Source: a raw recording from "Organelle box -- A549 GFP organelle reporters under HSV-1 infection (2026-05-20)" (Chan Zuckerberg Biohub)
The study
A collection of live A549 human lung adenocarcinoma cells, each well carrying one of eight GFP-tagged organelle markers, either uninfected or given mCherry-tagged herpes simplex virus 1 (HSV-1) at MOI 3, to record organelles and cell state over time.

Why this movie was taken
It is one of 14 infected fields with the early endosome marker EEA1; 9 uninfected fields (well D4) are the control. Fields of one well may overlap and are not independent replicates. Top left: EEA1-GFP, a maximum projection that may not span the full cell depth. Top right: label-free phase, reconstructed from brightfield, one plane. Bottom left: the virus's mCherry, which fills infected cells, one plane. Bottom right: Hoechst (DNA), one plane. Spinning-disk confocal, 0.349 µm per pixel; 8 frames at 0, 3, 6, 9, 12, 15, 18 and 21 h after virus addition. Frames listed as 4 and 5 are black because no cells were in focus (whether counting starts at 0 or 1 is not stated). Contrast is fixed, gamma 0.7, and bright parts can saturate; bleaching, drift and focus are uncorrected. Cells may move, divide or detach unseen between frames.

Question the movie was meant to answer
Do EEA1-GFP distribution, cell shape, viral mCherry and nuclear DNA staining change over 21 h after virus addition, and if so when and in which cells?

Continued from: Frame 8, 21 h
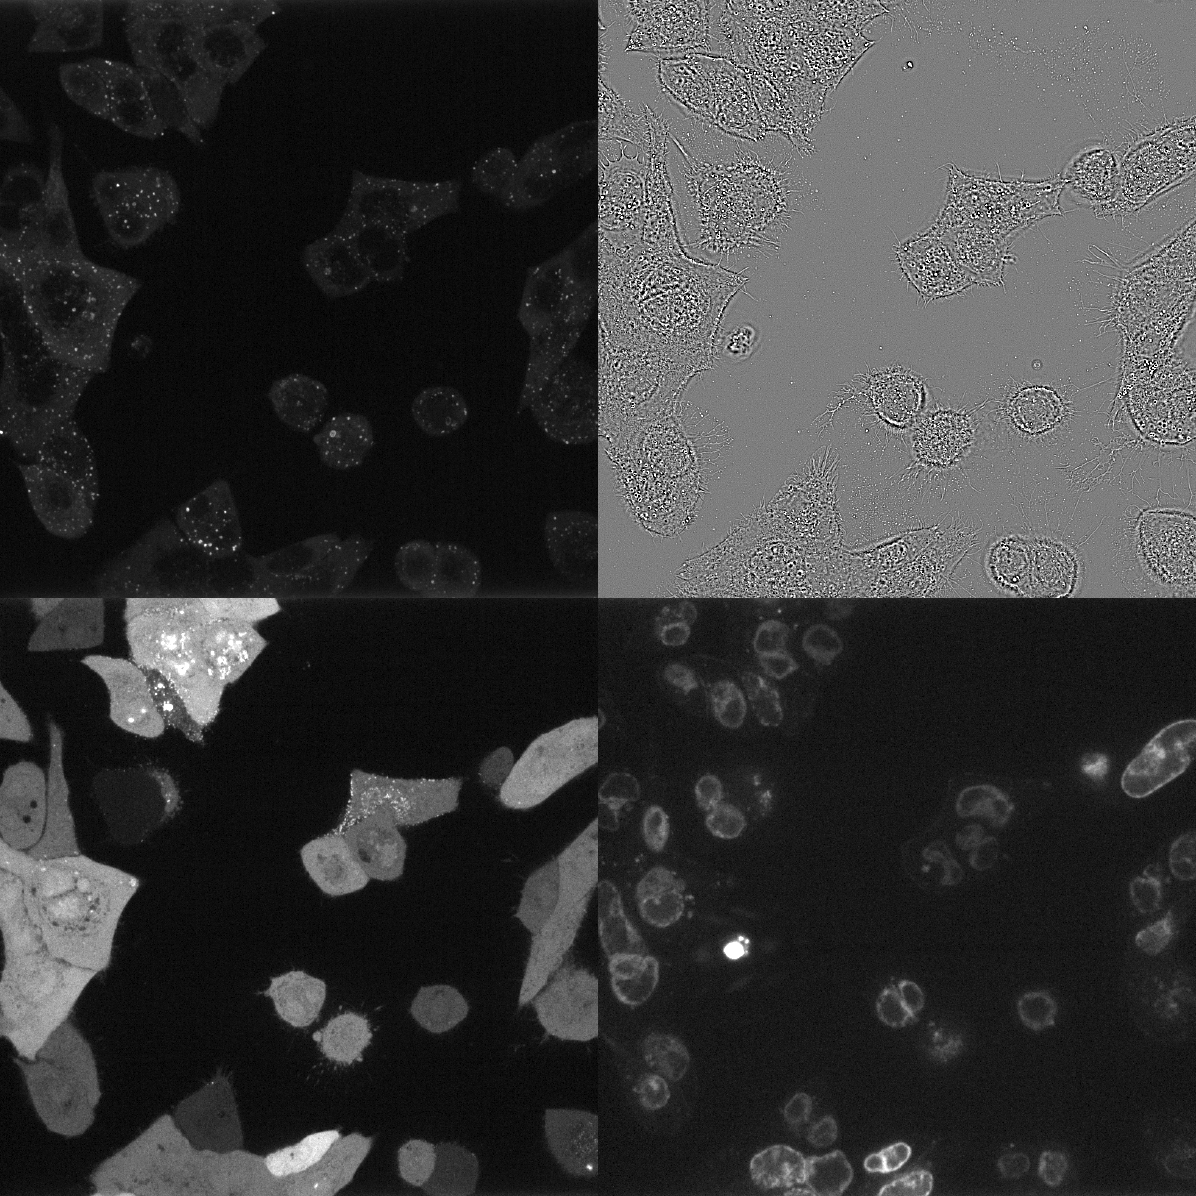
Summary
These epithelial cells sort endocytosed cargo through EEA1-positive early endosomes, while HSV-1 expresses its genes and replicates its DNA in the nucleus. At 0 h the cells lay in cohesive islands, with abundant endosomes, textured nuclei and no mCherry. By 3 h many had retracted, leaving fibres, though only one showed faint mCherry; uninfected islands did not retract. By 6 h about seventeen expressed it, and a few nuclei had become Hoechst rims around dark interiors, probably because replication compartments displaced host chromatin. The black 9 and 12 h frames hide the main spread. By 15 h every cell examined carried at least a trace of mCherry and most nuclei were rimmed. From 15 to 21 h, mCherry bodies broke into puncta in the central cell, several cells rounded, the nucleus of one small bridging cell probably condensed, and one dense body beside the left island fragmented, probably a dying cell. EEA1 puncta survived to 21 h but fell from about 48 to 19 per 1000 µm² of cell. Most cells stayed attached, so nuclear reorganisation far outpaced cell loss.

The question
The movie and the uninfected fields answer most of it. mCherry changes clearly: one cell at 3 h, about seventeen at 6 h, all those examined by 15 h. Hoechst texture gives way to rims in a few cells at 6 h and most by 15 h, including two mCherry-poor cells; uninfected nuclei dim but stay filled and keep dividing. Shape changes by 3 h, before mCherry is detectable in most cells: covered area falls by about a sixth at 3 h and over a third at 6 h, while three uninfected fields end up larger by 6 h. EEA1-GFP remains punctate, but its puncta thin out from 6 h, whereas uninfected cells keep 50–60 per 1000 µm² throughout; a second infected field loses them too. Bleaching alone therefore cannot explain the loss. Within the field the mCherry-poor cells keep many bright puncta, but some strongly positive cells do as well, so loss does not simply follow reporter level. Whether endosomes disappear, shed EEA1 or lose reporter supply is open. All infected fields come from one well and all controls from another, and the missing frames leave timing open.

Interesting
1. The bottom mCherry-poor cell already has rimmed nuclei at 15 h with only a trace of mCherry, which rises to a still weak level by 21 h, while it keeps bright endosomes. Reporter output may be uncoupled from nuclear takeover, or infection may be delayed. The lag is clear; its cause is uncertain. Staining for ICP4, ICP8 and endogenous EEA1 would test this.

2. The central cell's large perinuclear mCherry bodies at 15 h become finer puncta by 18 h, which gather near the nucleus and its neighbours by 21 h, while a row of puncta along its edge is present throughout. They could be viral assembly sites, lysosomal mCherry or aggregates. The redistribution is fairly sure, its identity is not. Faster imaging with capsid, trans-Golgi and LAMP1 labels would separate these.

3. Against the left mCherry-poor cell, an mCherry-positive neighbour shrinks from about 470 µm² at 6 h to 330 at 15 h, blebbing, then to a punctate crescent of 130 at 21 h beside patchy Hoechst signal. The shrinkage in this plane is clear; whether the cell is breaking down, being overlapped or being engulfed is not. Z-stacks with a membrane dye and caspase and acidification sensors would show which.

